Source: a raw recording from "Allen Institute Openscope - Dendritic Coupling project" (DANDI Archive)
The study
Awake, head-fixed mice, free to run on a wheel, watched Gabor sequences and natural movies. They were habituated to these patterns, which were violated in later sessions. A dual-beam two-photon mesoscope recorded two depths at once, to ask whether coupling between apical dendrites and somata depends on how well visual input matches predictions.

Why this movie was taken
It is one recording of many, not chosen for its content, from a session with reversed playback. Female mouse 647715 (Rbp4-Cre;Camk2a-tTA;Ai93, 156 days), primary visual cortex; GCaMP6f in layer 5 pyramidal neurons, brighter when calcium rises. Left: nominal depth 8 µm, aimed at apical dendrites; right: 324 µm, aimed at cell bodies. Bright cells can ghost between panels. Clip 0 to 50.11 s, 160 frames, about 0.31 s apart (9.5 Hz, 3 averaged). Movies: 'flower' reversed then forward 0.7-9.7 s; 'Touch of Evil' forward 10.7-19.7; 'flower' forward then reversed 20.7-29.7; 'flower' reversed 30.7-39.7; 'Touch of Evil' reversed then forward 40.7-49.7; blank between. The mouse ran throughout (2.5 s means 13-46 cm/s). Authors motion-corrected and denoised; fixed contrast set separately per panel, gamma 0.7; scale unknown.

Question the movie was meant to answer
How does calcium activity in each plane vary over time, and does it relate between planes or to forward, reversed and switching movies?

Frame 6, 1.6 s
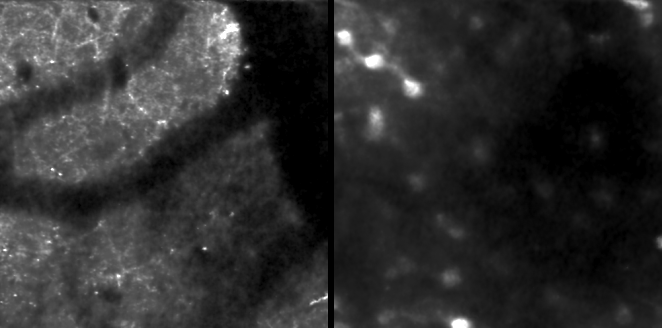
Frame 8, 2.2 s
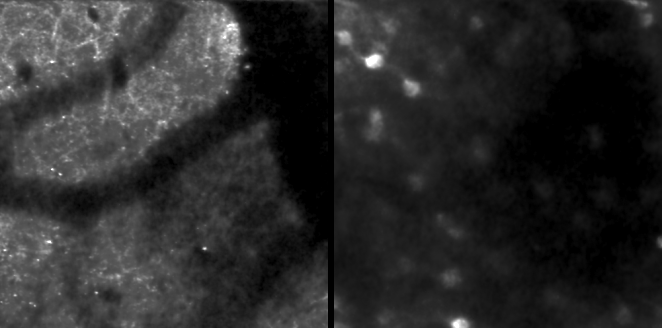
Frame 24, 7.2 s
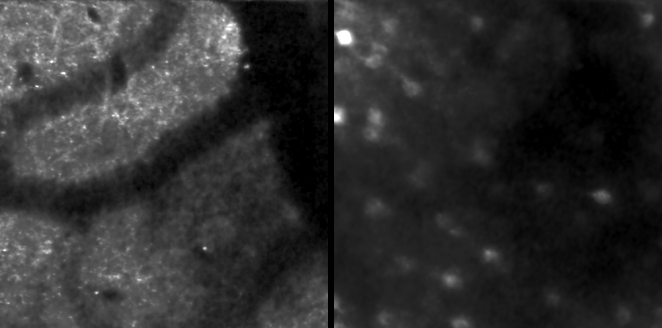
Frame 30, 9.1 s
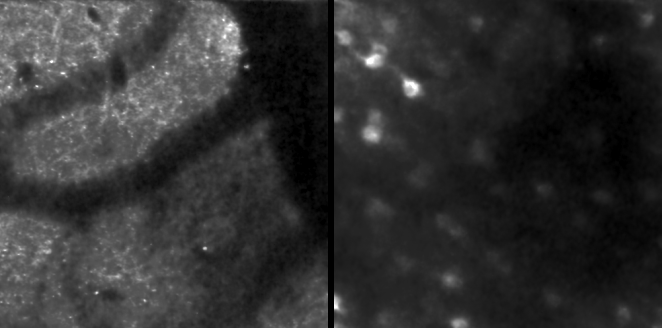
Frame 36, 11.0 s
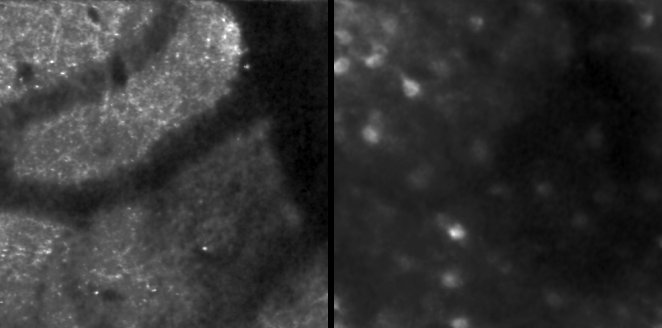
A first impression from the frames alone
The innermost cell's attached process takes up a variable share of calcium: strong in flower bursts, weak in 'Touch of Evil' bursts of similar somatic brightness. In the close-ups the process is clearly lit at 1.6, 8.5, 23.3 and 36.6-37.2 s. At 23.3 s it is conspicuous while the soma is still only moderately bright. At 14.2 and 41.3 s the soma is bright but the process is barely raised, and it is also weak at 39.4-40.0 s. Both 36.6 and 41.3 s are frames in which the soma had just jumped, so decay phase alone does not obviously explain the difference. If the process is this cell's proximal dendrite, this is a soma-dendrite ratio that can be followed within one plane, without matching across depths, and it varies with stimulus or burst type. Possible causes are dendritic input preceding the soma, or different burst strength or back-propagation. Residual somatic calcium, display saturation and a passing process of another cell are alternatives.

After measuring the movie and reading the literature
One cell's process glows most in big bursts
In one mouse visual-cortex neuron, over eleven calcium bursts, the process beside the cell body brightened disproportionately in the four largest, all during the 'flower' clip, while the seven smaller bursts from both clips overlapped, so an effect of the clip itself is neither shown nor ruled out.

A layer 5 cell in the deep plane has a process tapering from its soma. The first reader saw it bright in 'flower' bursts and faint in 'Touch of Evil' bursts of similar soma brightness, and suggested that stimulus or burst type sets the ratio.

What could not be shown comes first. All four large bursts were flower bursts, so size and clip are confounded. No other movie opened had a useful 'Touch of Evil' burst of this cell. The size relation described below did not repeat in the same cell a day earlier (two bursts, ratios 0.44 and about 0.4) or in the middle cell, which is saturated. There is no depth stack, so calling the process a dendrite is inference.

What is seen: over 11 bursts in one cell, the process/soma ratio ran from 0.07 to 0.48. The somas were not equally active. The four strong flower bursts clipped the display and no 'Touch of Evil' burst did; in unclipped pixels the soma rose 105-139 units against 37-62. The three smaller flower bursts have a dim process as well. Among the seven small bursts the clips overlap: flower 0.11, 0.10, 0.19; 'Touch of Evil' 0.13, 0.24, 0.07, 0.13. One steep relation to burst size fits all 11 (exponent 2.05, r 0.97, clip p 0.66) and survives leaving out any burst, though within the small bursts it is not significant.

What goes against this reading: a frame-by-frame model prefers a lower gain during 'Touch of Evil', 0.66 near and 0.35 far. I first put that down to two bursts; it survives removing them and all four large bursts, and beats 19 of 19 near and 18 of 19 far label shifts. These epochs also differ in running, starting level and time, so this is a lead, not a result.

Could processing make it? Clipping produced the impression of similar somas. Three-frame averaging of a simulated linear process changed the ratio only 1.35-fold. A same-distance halo scaled nearly linearly (exponent 1.13), but a control spot at another cell gave 1.52, so glare or flank placement may contribute. Denoising and axial movement were not testable directly. The middle soma adds light at 1.6 and 33.4 s but is silent at 36.9 s, the strongest event.

At 8.2 and 23.3 s the process is further along its rise than the soma. It also decays faster, as expected of a thin compartment.

The nearest opened paper finds that small somatic events fade more along layer 5 dendrites in awake V1, with coupling unaffected by visual stimulation or running. Burst size is therefore the best but modest account; mechanism was untested.

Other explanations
1. Clip-dependent recruitment, about 15%. For: a separate 'Touch of Evil' gain improves the kinetic model, 0.66 near and 0.35 far. It survives dropping 1.6 s, 36.9 s, both, or all four large bursts (near 0.60-0.78, far 0.37-0.45), and exceeds 19 of 19 (near) and 18 of 19 (far) circular shifts of the clip labels. Far residual by rise rate p 0.04, uncorrected. Against: near burst peaks show no residual (p 0.66, 0.29); small-burst near ratios overlap; these epochs also differ in speed, start level and time; one cell, four bursts.
2. Middle soma or passing process, about 8%. For: at 1.6 and 33.4 s the middle soma fires and the far end brightens toward it. Against: at 36.9 s the middle soma is silent and the process is strongest.
3. Axial movement with running, about 10%. Ratio against speed rho 0.34, p 0.30; size-corrected residual against speed 0.40, p 0.22, the right sign but not significant. Left-plane components do not track the ratio, a weak proxy. Not excluded.
4. Kinetics and 3-frame averaging alone, about 5%. A simulated linear process with assumed time constants gave only a 1.35-fold ratio range and exponent 0.90.
5. Optical glare, flank placement, clipping or denoising, about 10%. Clipping made unlike somas look alike. Control halo exponent 1.13, but 1.52 at another cell's spot.
6. Dendritic input preceding the soma, about 2%: partial leads at two bursts, untestable at 0.31 s per frame.

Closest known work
Nearest opened: PMC6974354 (passages). Same: awake V1 layer 5, soma against trunk; peak correlation 0.74; small events attenuate more toward the dendrite; ex vivo, coupled events reflect high-frequency firing or strong tuft input; visual stimulation and running did not change coupling, and amplitude residuals were examined by condition. Differs: GCaMP6s, planes 170 um apart, gratings or darkness, 11 soma-trunk neurons. Left as new here: only one cell's within-plane example under natural movies, and an untested clip gain that their gratings do not address.
PMC5504123 (passages): slice, basal dendrites; calcium depends on spike pattern in thick-tufted cells. 
PMC6664352 (passages): review; calcium decays faster in the proximal apical dendrite than the soma (soma about 150%).
PMC10860604 (passages): same project family, compartments not matched.
PMC6821494 (abstract only): most dendritic transients coincide with global events.

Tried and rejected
Soma core as burst size: clipped; never-saturated pixels used, and the core gave a similar exponent (2.2). Maximum rise rate: near r 0.88, clip p 0.29; far p 0.04. Far segment as main readout: contaminated at 1.6 and 33.4 s. Speed and start level: rho 0.34 and -0.38, not significant. Left-plane components as depth proxy: uninformative. Positive control in other soma-process pairs: main middle cell saturated, exponent 1.05; previous-day middle cell had 3 events, saturated; previous-day cell at the top had 4 events, exponent 0.64, mostly near noise. None confirms a general size law. My earlier reason for distrusting the kinetic clip gain, that it leaned on two bursts, was wrong: it survives their removal.

